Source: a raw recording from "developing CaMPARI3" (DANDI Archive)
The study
CaMPARI is a fluorescent calcium sensor that violet light converts permanently from green to red while calcium is high. Its fluorescence also dims reversibly on binding calcium, so active neurons get darker, opposite to GCaMP. To develop CaMPARI3, CaMPARI1 and candidate variants were expressed in mice with viral vectors and compared by two-photon imaging.

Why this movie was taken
The collection compares variants in living visual cortex. Here: CaMPARI1 variant 12, retro-orbital PHP.N-capsid virus, living mouse phpV12-4 (P60), 60 µm deep by the recording's name, 950 nm excitation. Recorded during visual stimulation, type and timing not stored; whether violet light was given in this excerpt is not stated. Left: fluorescence. Right: the same area, fall below each pixel's 85th percentile in the clip, in noise units (1 black, 15 white); dimming appears white. 150 frames, 0.4 s apart (12 raw frames averaged), 0–59.6 s; a 172x172 px crop, enlarged 2-fold; scale not recorded. Smoothed in time and space; crop and excerpt placed to include the clearest local dip in the authors' traces, so not a random sample. Motion and bleaching not corrected; noise, tissue movement, bleaching, stray light or vessel shadows can also show on the right.

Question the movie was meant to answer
Does this variant's fluorescence change during visual stimulation, and if so where, when and how locally?

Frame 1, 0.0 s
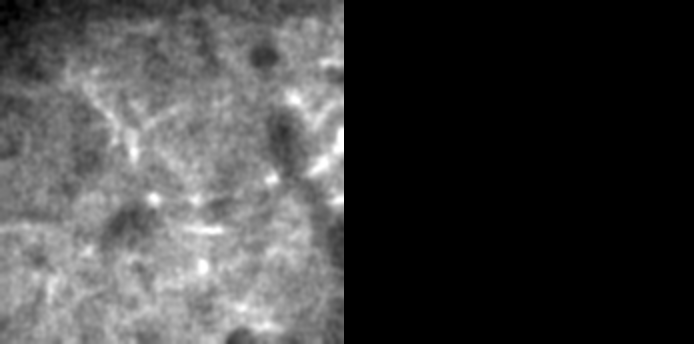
At 60 µm, this is probably layer 1 of visual cortex, where the apical dendrites of deeper pyramidal neurons branch among incoming axons and sparse local cells. CaMPARI1 variant 12 fills these processes: a forked process, probably a dendrite, and several short bright segments and spots, likely dendrites or axons crossing the plane, stand out from a diffuse glow of fibres too fine to resolve. The round and elongated unlabelled gaps are probably blood vessels, though some could be unlabelled cell bodies.

When a neuron here is driven by visual input, spikes and synaptic currents open calcium channels. Calcium then binds the sensor's calmodulin, which grips its peptide partner and dims the chromophore until pumps and exchangers clear the ion. Conversion to the red form also needs violet light, so this excerpt chiefly tests the reversible dimming. A calcium signal should darken one neuron or branch and then recover, whereas bleaching would dim the tissue without recovery and movement would shift edges.

For now the tissue shows no measurable dimming anywhere, as the drop map is entirely black. That fits low, resting calcium, but the map is relative to each pixel's own bright level and an unbleached start also favours black, so it does not prove that the neurons are silent.

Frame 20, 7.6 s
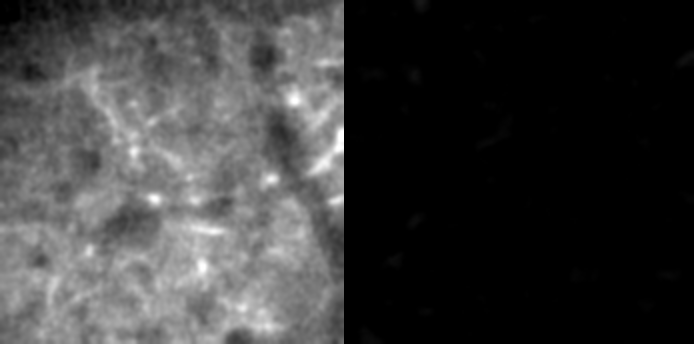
The neurons show no local calcium response yet, but the whole tissue is already losing brightness. Fluorescence falls about 5% across the field by 7.6 s, mostly in two drops of about 2% each, over the first 1.2 s and from 4.4 to 5.6 s, with only slight recovery between them. The drop map misses this because each point is compared with its own 85th percentile over the clip, which the bright early seconds exceed. Bleaching of the sensor should be fastest when imaging begins and probably carries the overall decline; the quick drops could also come from changing excitation, blood absorption or calcium entering many fibres together. No neuron or branch leads.

The forked process, the short segments and the bright spots keep their places, and their contrast varies no more than noise would make it. Apparent fading of one arm and sharpening of a neighbouring fibre therefore need neither calcium entry nor a change of focus. The few faint patches on the map are scattered at the bottom of its scale and follow no process.

The elongated gap stays dark with a steady width, most simply a blood vessel whose unlabelled blood excludes the sensor.

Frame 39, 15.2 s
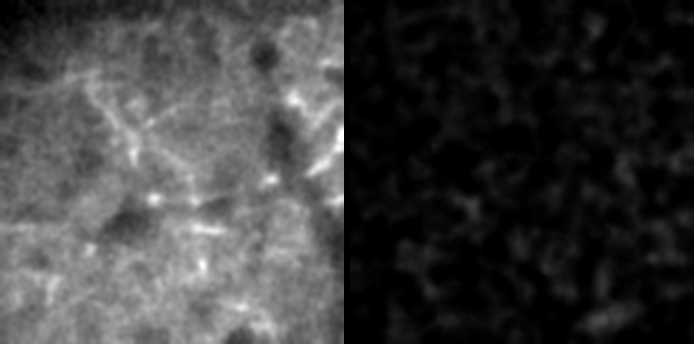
The neuropil, the mesh of fine dendrites and axons, continues its field-wide loss of brightness rather than starting a new response. It loses a further 3% or so between 7.6 and 15.2 s, part of it in a small common drop near 13–14.4 s. The drop map is nearly black at 8.8 s and fills with scattered patches from about 10 s chiefly because more and more of the tissue now falls below its own reference level; the decline itself began with the recording. A gradual loss that follows no particular process fits bleaching best. Calcium spread over many fibres could add to it, but only a clear recovery would favour that.

The processes hold their positions and contrast, so the decline is not tissue sliding sideways through the image, although a very small axial drift is harder to exclude. The strongest map patch at 15.2 s overlaps a bright cluster near the bottom of the field. It is no deeper than the noise elsewhere, so it is not evidence of local calcium entry or of tissue leaving focus.

The faint patches at 7.6 s had mostly cleared by 8.8 s as the whole field briefly steadied, so they carry no separate biological event.

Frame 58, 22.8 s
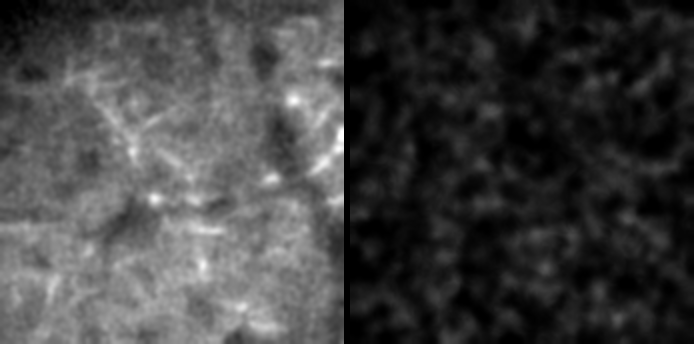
The neuropil dims in a quick, field-wide step rather than by one neuron or branch responding. Brightness is level until 18.0 s, falls about 2.3% by 19.2 s, then regains roughly a third of that by 22.8 s; on the drop map the haze thickens almost everywhere and then thins slightly. Bleaching alone should neither step within about 1.2 s nor reverse. A brief shared input to layer 1, sensory or arousal-related, could raise calcium in many fine fibres together, and CaMPARI1 is known for slow calcium release (PMC6202339), which could prolong the dimming.

The fall is nearly the same fraction, about 2%, in bright processes, diffuse neuropil and unlabelled gaps. That uniformity suits a change in light reaching or leaving the tissue, from the laser or from blood in overlying vessels, at least as well as calcium. Scattered neuropil light also fills the gaps, so calcium is not excluded. Tissue motion is a poor explanation, because the processes keep their positions and contrast.

The brighter map patches change place and none marks a responding process. The patch near the bottom at 15.2 s clears by 17.6 s and returns faintly near 22 s, each time no deeper than noise.

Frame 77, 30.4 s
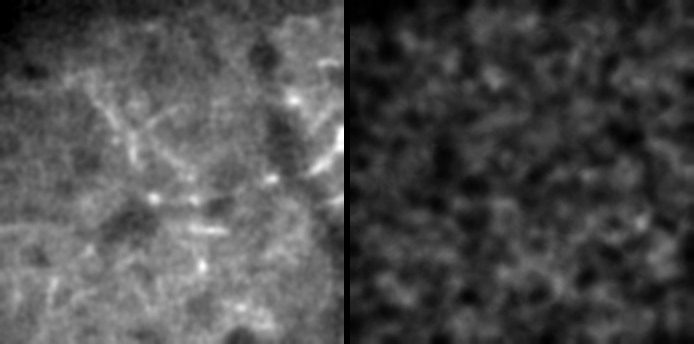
The upper end of the forked process and the neuropil around it give a clear local response of the kind calcium should produce. The tissue starts to dim near 24 s, with two weak patches flanking the end at 25.2 s, then the end itself joins and the patch reaches its depth at 26.4–26.8 s. There the core is about 8% dimmer than nearby tissue. It is half recovered by 27.6 s and back to baseline near 29 s. This is by far the strongest local change so far, and it fits calcium entering fine dendrites or axons, dimming the sensor and being cleared within seconds.

The visible end nearly fades out, while diffuse tissue beside it dims too. Defocus of one process should spread its light rather than darken its surroundings, and other processes stay in place, though slight local motion is not excluded. The lower stem does not dim. In layer 5 tufts, calcium transients usually involve nearly every branch (PMC6974354), so the source may be a different neuron's overlapping fibres, or one branch responding alone.

Separately, the whole field brightens about 1.6% from 24.0 to 27.6 s, then dims about 2.4% between 28.8 and 30.0 s. This reversal resembles the earlier common step and cannot be bleaching alone.

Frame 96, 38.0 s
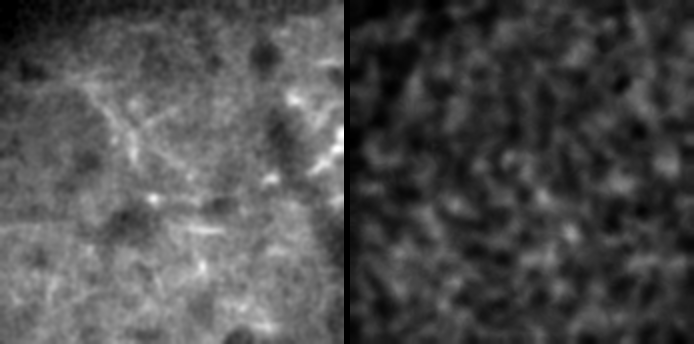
The dim neuropil just beyond the upper end of the forked process appears to respond again, more weakly and in a smaller place. It is 2–3% down from about 31.6 s, eases slightly near 34 s, reaches about 5% at 35.2–35.6 s and recovers by 36.8 s. This is not the core of the earlier patch: the process's upper end shows no comparable dip now. It coincides instead with the outer flank where that event began at 25.2 s. Renewed calcium entry into a few fine fibres crossing that flank is therefore plausible, but the signal lies close to the noise, and its main support is this overlap. The processes stay in place, so motion has no visible signature here, yet without stimulus timing the dimming cannot be called visually driven.

At 38.0 s, map patches fall on a bright spot by the lower arm and on the end of the nearby short segment. They are small and caught at one late moment; noise is sufficient to explain them, and neither calcium nor axial movement needs to be invoked.

The neuropil as a whole holds nearly level from 30.4 s and brightens very slightly to 37.2 s, so the persisting map haze is earlier loss carried forward. A new common fall is just starting at 38.0 s.

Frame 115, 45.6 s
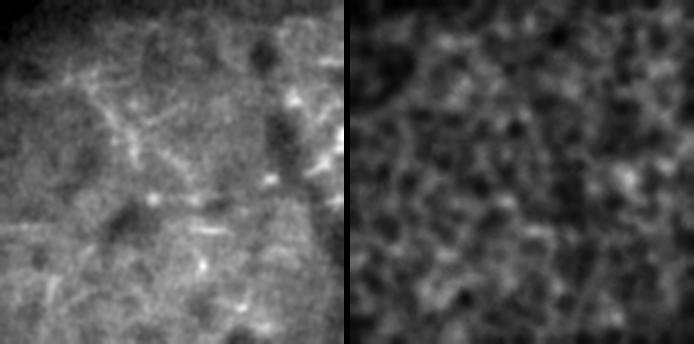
The neuropil takes another common step down, and no neuron or branch gives a convincing new calcium response. Brightness falls about 2% from 37.6 to 38.8 s, climbs back by roughly 1% to 42 s, dips again to 44.4 s and is partly recovered at 45.6 s. Swings in both directions over seconds are not what bleaching does, although bleaching may set the slowly falling baseline. Shared calcium input, changing excitation or blood absorption remain possible. The upper end of the forked process and the flank that dimmed near 35 s show no comparable repeat.

The neuropil below the blunt unlabelled gap carries a patch that reappears between 41.6 and 45.6 s. It is no deeper than the noise elsewhere, so sustained calcium in fibres there is a guess the movie does not support.

At 45.6 s the strongest map patch sits at the bright spot beside the vessel's lower end. A brief calcium rise in that process is possible, but the dip only just approaches significance and comes in the last moment shown. The vessel's dark band keeps its width and depth, so neither vessel widening nor a shift of its edge is seen.

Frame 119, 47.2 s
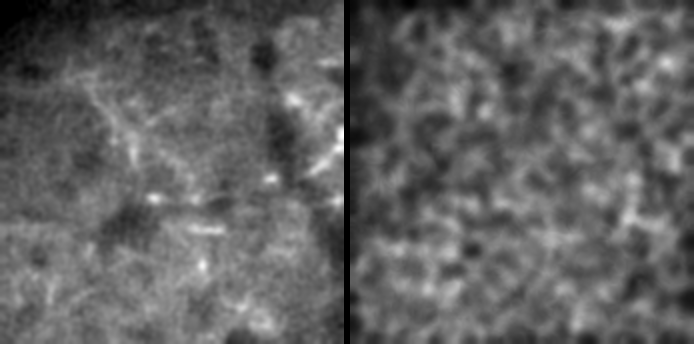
The neuropil dims across nearly the whole field in the fastest common step so far, rather than through one neuron or branch. Brightness is nearly level until 46.4 s and has dropped about 2.6% from its 46.0 s level by 47.2 s, still falling. That is too quick for bleaching alone. It resembles the common steps beginning near 18, 28.8 and 37.6 s, the latest about 9 s apart, so something recurrent may be acting on the tissue: a repeating shared input, slow vessel oscillation or a fluctuating laser.

Bright processes, diffuse neuropil and unlabelled gaps all lose light. Calcium rising in many fine fibres could do this, with scattered light carrying the change into the gaps, but lower excitation or greater absorption in overlying blood would do it directly. In mouse visual cortex, gratings dim even calcium-insensitive GFP, which has been linked to vessel dilation (PMC12119086). Motion is an unlikely cause, because the processes keep their positions and contrast.

The dimming at the bright spot beside the vessel has weakened by 46.8 s. A branched patch below the vessel's lower end at 47.2 s is no deeper than noise, and the upper end of the forked process does not repeat its earlier event.

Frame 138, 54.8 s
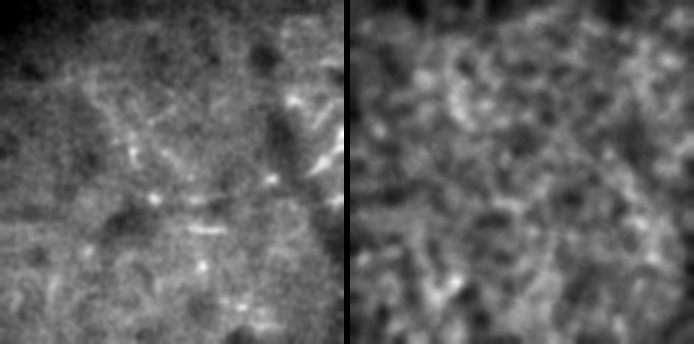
The neuropil finishes its common dimming near 48 s, slowly regains about 2% by 51.6 s, then dims again by about 1.5% to 53.6 s before easing upward. Fast falls followed by slower partial recoveries are the recurring pattern here. Bleaching cannot reverse, so it explains only the baseline. Shared calcium input, changing excitation or blood absorption could each produce the swings; the fine processes do not move with them.

No single neuron gives a convincing response. The T-shaped patch over the short segment and the bright spot below it at 51.2–52.4 s is no deeper than the mottle elsewhere, so it is not evidence of calcium entering connected fibres. The stem of the forked process dims slightly from about 52 to 55 s, by some 2–3% relative to nearby tissue. A weak dendritic calcium signal would look like this, but the change lies near the noise and has no compact core like the event at 26.4 s.

The spot beside the vessel dims again near 48.4–48.8 s and recovers. A small calcium signal in that process is possible on two brief dips, each only marginally above noise. The vessel's band stays steady in width and depth, so its edge is not seen to shift.

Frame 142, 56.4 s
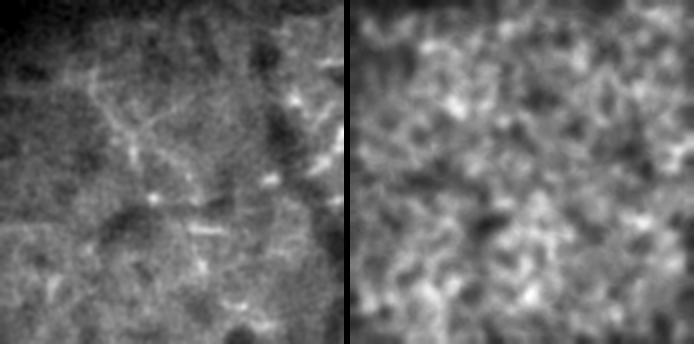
The neuropil enters another common dimming, again without one neuron leading it. Brightness changes little until 55.6 s and is about 1.7% lower by 56.4 s, still falling. It begins about 9 s after the 46.4 s step and like it is too quick for bleaching alone. Shared input raising calcium in many fine fibres could do this, but so could lower excitation or overlying vessels absorbing more light. The repeat at a similar interval makes a recurrent source more plausible without saying whether it is the stimulus, the vessels or the laser.

The forked process, its side branch and the nearby bright spots keep their positions, and no change in their contrast exceeds noise. Their apparent sharpening and softening therefore do not show motion, and a small axial shift would not readily dim bright processes, neuropil and gaps by a similar fraction.

The patch on the process's upper stem at 55.6–56.4 s is likewise no deeper than the mottle in the rest of the field. Calcium in a short stretch of dendrite cannot be read from it.

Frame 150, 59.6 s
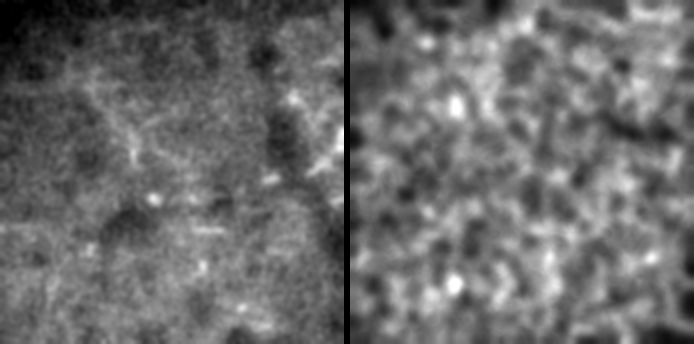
The neuropil reaches its dimmest point near 57 s and then regains about 1% by 59.6 s, a shallow version of the slow recoveries after earlier steps. Shared calcium input could be clearing, or excitation or blood absorption could be returning toward their earlier level. It ends about 15% below its starting brightness, and bleaching probably accounts for much of that lasting loss.

No local calcium response is established here. The patches on the forked process's upper stem, beside the bright spot near the vessel's upper end and below the blunt gap all lie within the range of noise. The very end of the clip also has fewer neighbouring frames to smooth over, which makes the mottle there coarser and brighter. The processes hold their positions, so the patches do not show the dendrite leaving focus either.

Overall, the dimming and full recovery around 26.4–26.8 s at the upper end of the forked process remains the one strong local event consistent with reversible calcium dimming. The weaker dimming of its outer flank at about 32–36 s is a plausible partial repeat. Without stimulus timing, neither can be called visually driven.

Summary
CaMPARI1 variant 12 fills a mesh of fine dendrites and axons, probably in layer 1, with a forked process, likely a dendrite, standing out among unlabelled gaps that are probably vessels. When a neuron is active, calcium enters, binds the sensor and dims it; pumps and exchangers then clear the calcium and brightness returns.

Over the minute the whole field lost about 15% of its fluorescence, fastest at the start, where the drop map cannot show it. Bleaching probably carries most of this; any violet conversion would also remove green signal permanently. On top came common falls of 2–3%, each within about 1.2 s and partly recovered over the following seconds, beginning near 0, 4.4, 18.0, 28.8, 37.6, 46.4 and 55.6 s. One local event stands out: the upper end of the forked process and the tissue around it dimmed by about 8% at 26.4–26.8 s and recovered by about 29 s, as brief calcium entry would predict. The flank beyond that end dimmed again, weakly, at about 32–36 s. The processes kept their positions and contrast within noise throughout, so there is no visible sign that movement shaped these changes, though motion faster than the averaging or a very small axial drift would escape notice.

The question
Partly. The variant's fluorescence does change locally and reversibly, but the movie cannot show that visual stimulation causes it. The best evidence is the event at the forked process's upper end: onset near 24 s, depth at 26.4–26.8 s, half recovery by 27.6 s, involving both the visible end and neighbouring diffuse tissue but not the lower stem. The later dimming at 32–36 s reaches about 5%, lies on the outer flank of the first event rather than its core, and is close to noise. Other small patches, including those at 59.6 s, are marginal or indistinguishable from noise. The field-wide steps are reversible but similar in bright processes, neuropil and gaps, so excitation, blood absorption and shared calcium cannot be separated. Stimulus timing is missing, and the crop was chosen for a clear dip, so response frequency cannot be judged.

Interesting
1. The neuropil made abrupt common steps, the last five 9–11 s apart. Neural input, a repeating stimulus, laser fluctuation or slow vessel oscillation could pace them. Vasomotion is studied at 0.05–0.25 Hz in awake mouse brain (PMC12361817), and gratings dim even calcium-insensitive GFP in visual cortex (PMC12119086). Confidence in a neural cause is low. Stimulus, laser-power, pupil and running records, plus a calcium-insensitive fluorophore, would separate these.

2. The upper end of the forked process dimmed while its lower stem did not. Layer 5 tuft transients are usually shared by nearly all branches (PMC6974354), so either another neuron's fibres overlap that end or one branch was active alone. Confidence in calcium is moderate, in the source low. In a deeper recording of the same mouse, a cell body dims by about 17% and recovers within seconds, so the size and pace are reasonable for this variant. Sparse labelling with fast volumetric imaging could identify the source.

3. The outer flank of this spot dimmed early in the first event and again, without the core, at 32–36 s. A few fibres may join a larger group once and fire alone later. Confidence is low. Repeated trials with stimulus times, and a spectrally separate calcium sensor, would test whether the same fibres recur.

